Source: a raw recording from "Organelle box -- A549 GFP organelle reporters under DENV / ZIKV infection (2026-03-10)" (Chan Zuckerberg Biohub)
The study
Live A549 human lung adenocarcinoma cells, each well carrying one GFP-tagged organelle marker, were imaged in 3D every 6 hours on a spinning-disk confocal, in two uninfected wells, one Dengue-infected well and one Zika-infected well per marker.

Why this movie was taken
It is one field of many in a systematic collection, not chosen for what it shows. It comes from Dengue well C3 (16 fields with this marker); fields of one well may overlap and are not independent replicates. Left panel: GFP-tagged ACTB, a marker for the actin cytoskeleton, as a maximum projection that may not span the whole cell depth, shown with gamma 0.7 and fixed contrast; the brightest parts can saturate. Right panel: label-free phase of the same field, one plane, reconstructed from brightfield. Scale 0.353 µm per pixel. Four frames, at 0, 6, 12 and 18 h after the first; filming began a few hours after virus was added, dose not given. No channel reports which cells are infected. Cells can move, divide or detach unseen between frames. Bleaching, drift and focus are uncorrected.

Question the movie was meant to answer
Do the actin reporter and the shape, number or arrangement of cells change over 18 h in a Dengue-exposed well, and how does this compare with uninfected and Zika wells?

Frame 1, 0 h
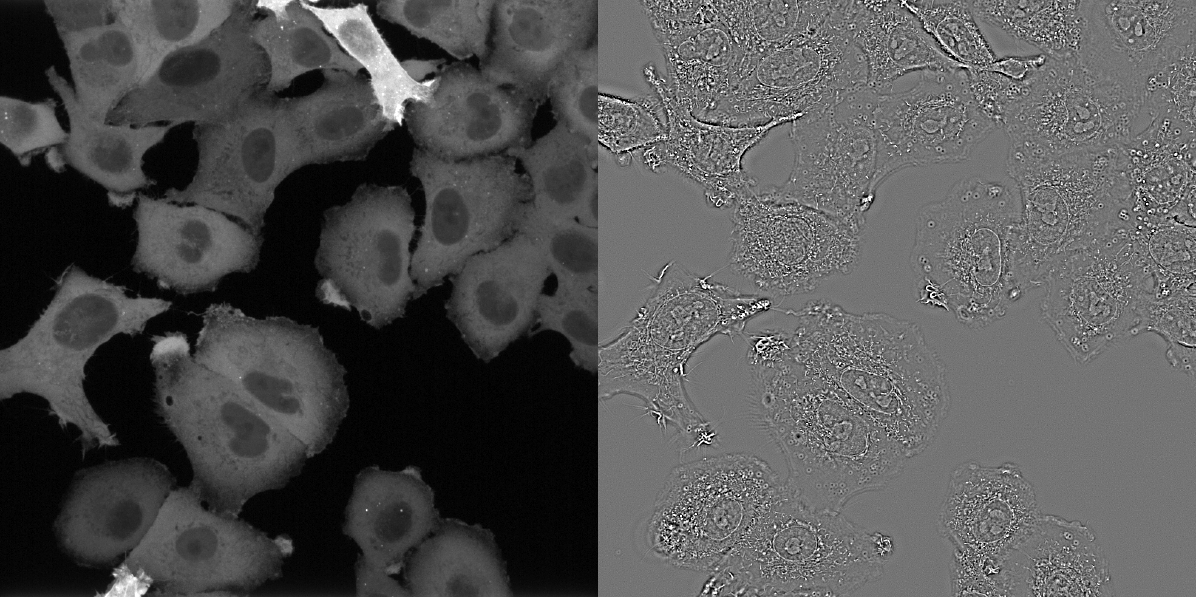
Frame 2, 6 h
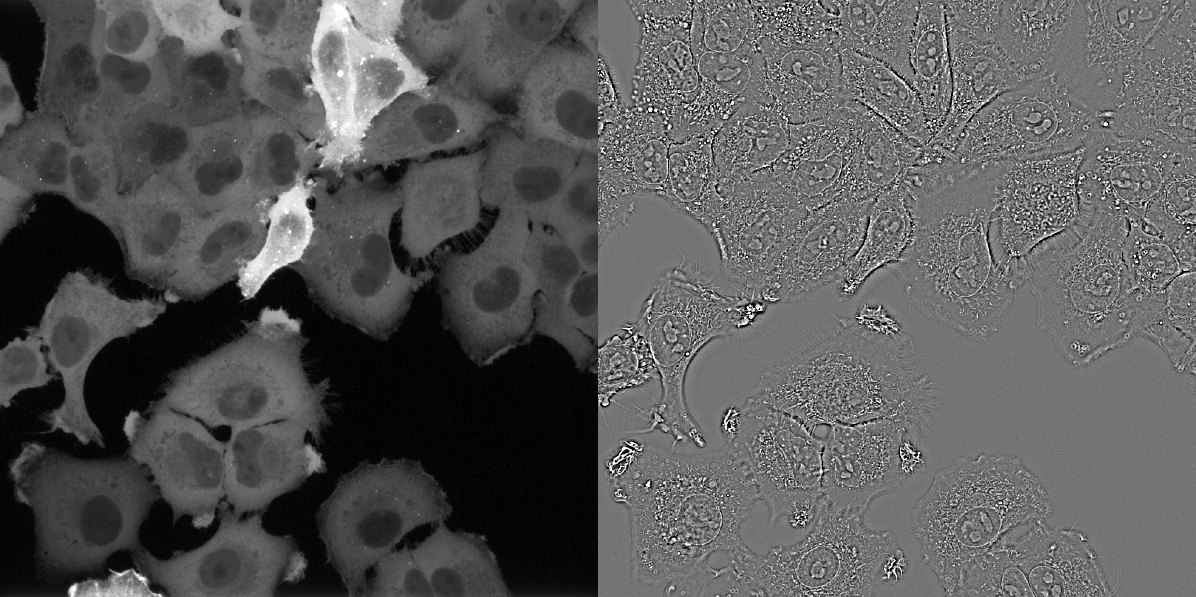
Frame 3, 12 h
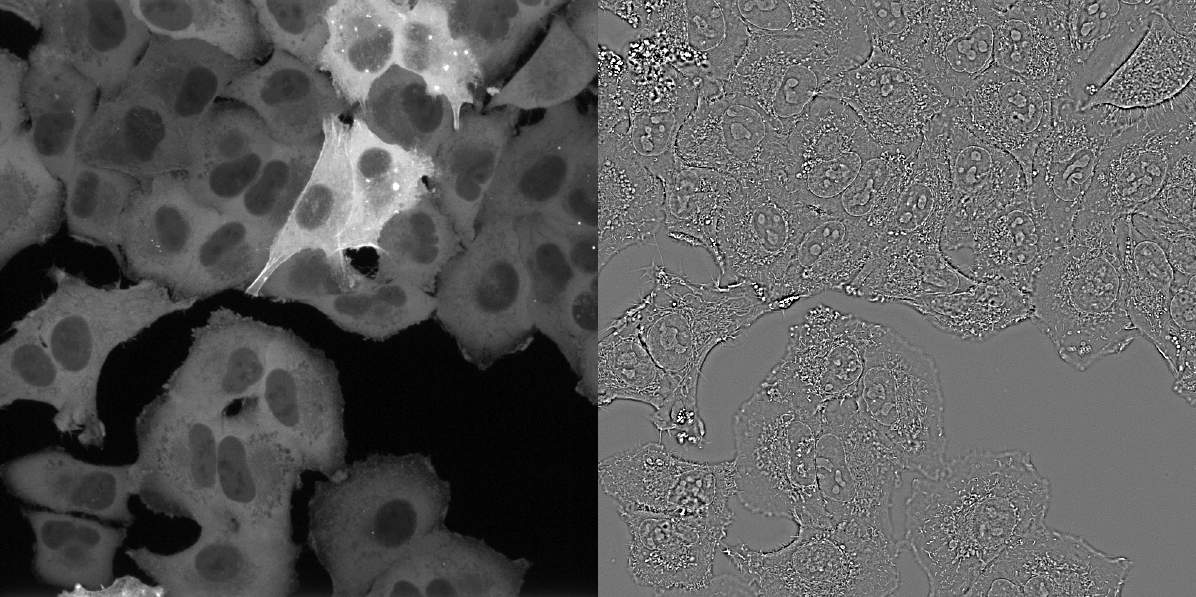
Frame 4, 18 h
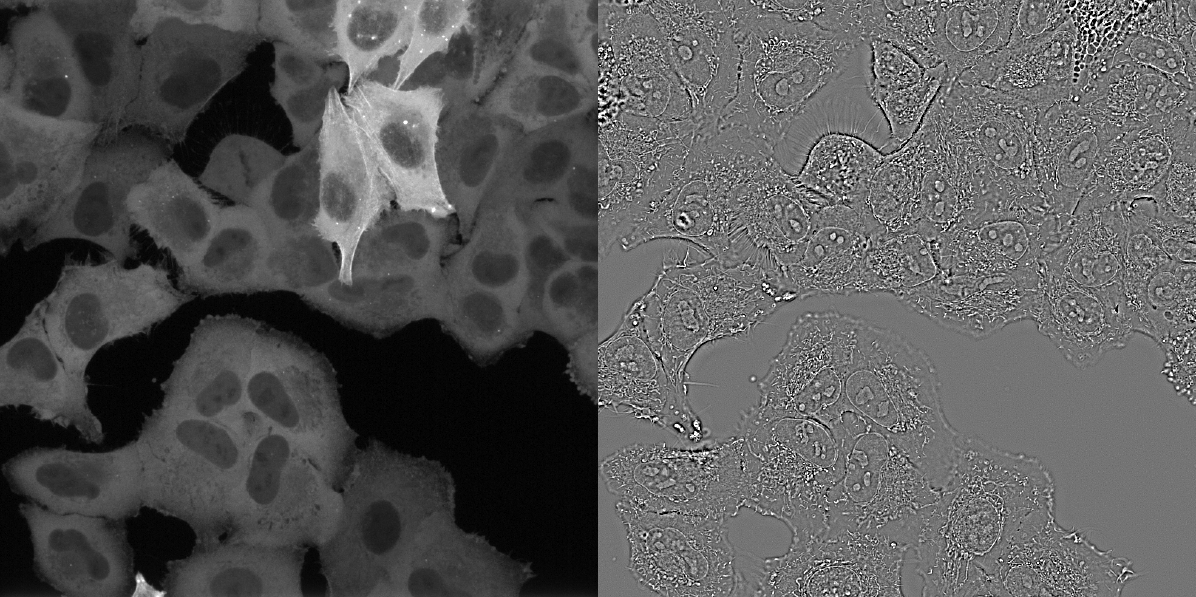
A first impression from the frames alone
Honeycomb of probable vacuoles appears within one 6 h step. Frames: phase at 18 h shows tightly packed compartments with sharp walls at the top right. They are absent there at 12 h, and their tapered end matches small ACTB-GFP-excluding holes. Knowledge: flavivirus infection can cause vacuolation, but so can stress, methuosis or lipid overload. Inference: one cell has filled with large cytoplasmic compartments while its neighbours look ordinary, so the trigger is probably cell-specific, such as infection, death or division stress. This is the best candidate for a virus-related change in the field, but infection is unreported.

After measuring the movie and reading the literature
Foamy vacuoles fill scattered Dengue-well cells at 18 h
In three of three Dengue-well fields examined, at least one cell region was packed with bubble-like compartments at 18 hours, while none was seen in two uninfected fields, but with one Dengue well and no infection marker this does not show that the virus caused it.

Three things come first. No test here can say whether the vacuolated cells are infected, which organelle swelled, or how often uninfected cells do this: no channel marks infection, no z-stack is available, and six of the 62 fields were opened.

What is seen. At 18 h the top right of this Dengue-well field holds one edge-cut region of polygonal compartments, absent there at 0, 6 and 12 h. About 71 compartments have a median diameter of 1.8 um and a maximum of 3.9 um. Peak density is 13 within 25 px, against 7 or fewer in the other 23 frames of six movies, with a detector tuned to find this case. Stage drift is below 0.5 px, but a cell could have crawled in already foamy.

Are they vacuoles? Lumens are dark where dense nucleoli are bright, as dilute contents would be, though focus can flip contrast in one plane. The tapered end matches ACTB-GFP holes (r 0.59, 0 of 300 windows), but the main body does not beat chance (r 0.21). DENV_15 is the better case: 2-5 um compartments, each readable as a GFP hole. I put true intracellular vacuoles at about 80%; packed lipid droplets remain the main optical rival.

Could processing make it? The phase panel is one reconstructed plane with clipped contrast, which can sharpen walls, and it misses vacuoles at other heights. The GFP projection can hide holes under or over other cytoplasm, which may explain the weak match. Neither is likely to create a local honeycomb with ordinary neighbours. Six-hour sampling hides the onset.

Does it repeat? 3 of 3 Dengue fields have a foamy region at 18 h; 0 of 2 uninfected fields do, by unblinded eye. In DENV_8 a cell pair in the same place looks ordinary at 12 h, and one is foamy at 18 h. The Zika field has only three rings and a cell in a moat, not counted. The detector supports DENV_8 (40 against 5-16) but not DENV_15, and an uninfected field has six large compartments at 0 h. Even with independent fields, 3/3 against 0/2 gives p = 0.1; the three share one well. A link to infection is therefore near even (about 45%).

Nearest opened paper: 88% of Zika-infected neural progenitors had vacuoles, called paraptosis-like. Dengue vacuolates blood phagocytes, and A549 can vacuolate without virus (abstract). Seven searches found no report in Dengue-infected A549. What is left as new is a live, label-free example in a Dengue well, with its cause open: a possible new case of a known kind.

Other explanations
1. Vacuolation unrelated to infection (stress, methuosis-like swelling, early death, failed division), about 35%. For: only scattered cells; a drug causes methuosis-type vacuoles in A549 (abstract). Against: none in two uninfected fields, which cannot exclude a rare event. Needs: blind count in 31 uninfected fields; not possible here.
2. Packed lipid droplets with contrast altered by focus, about 12%. For: droplets with dark or bright centres occur in all wells, and droplets also exclude GFP; the main-field median of 1.8 um does not exclude them. Against: polygonal thin-walled compartments up to 4-5 um. Needs: phase stack or lipid stain.
3. Debris or another cell lying above, about 5%. For: the main honeycomb body has no GFP match above chance. Against: debris would not remove GFP from a projection, and the taper and DENV_15 have holes. Needs: z-stack.
4. Reconstruction or display artefact, under 3%. Against: local, ordinary neighbours in the same frame, structure matched in GFP in two fields.
5. Engulfment or cell-in-cell: possible for ZIKV_1 and DENV_8, not evident in the main field; not separately scored.

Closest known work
PMC9555206 (passages read), the nearest that I opened: 217 of 247 Zika-infected neural progenitors (88%) had vacuoles, described as paraptosis-like. Same: vacuoles filling flavivirus-infected cells. Differs: Zika, neural cells, infection marked. What is left as new: Dengue well, A549, live label-free view with a 6 h bracket, cause unproven.
PMC5470047 (Monel et al. 2017): not openable, known through a check. Zika, massive ER-derived vacuoles in HeLa, fibroblasts, astrocytes.
PMC8121593 (passages read): Dengue raised vacuolated mononuclear blood cells at 24 h from 24% to 83%. Same virus; differs: blood phagocytes, stained smears.
PMC11496782 (passages read): unstained live phase imaging of Japanese encephalitis virus in Vero; convoluted membranes and nuclear puncta; no foamy vacuoles in the passages read.
PMC9267113 (abstract only): drug-induced methuosis-type vacuoles in A549 without virus.
PMC7508361 (search opening only; not opened): Zika in human myoblasts.

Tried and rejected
Everything that went against the reading:
- Two detector settings missed the visible honeycomb; not used as nulls. A first registration script failed.
- Phase-GFP match not above chance for the main honeycomb body (r 0.21, 7% of null windows) or the DENV_8 box (r 0.24, 16%).
- Detector does not separate DENV_15 from controls: peak 4, equal to uninfected frames at 0 h and 6 h.
- Large compartments (30 px or more) at 18 h: 13, 6 and 2 in the Dengue fields, 5 in Zika, 1 and 1 in uninfected; but uninfected1_4 has 6 at 0 h and DENV_8 only 2 at 18 h.
- Phase texture rises with time in all wells and is highest in the main field, a bias of fixed thresholds.
- Drift as cause: rejected.
- A bright granular mass at top left of the main field at 12 and 18 h looks different and was not counted.

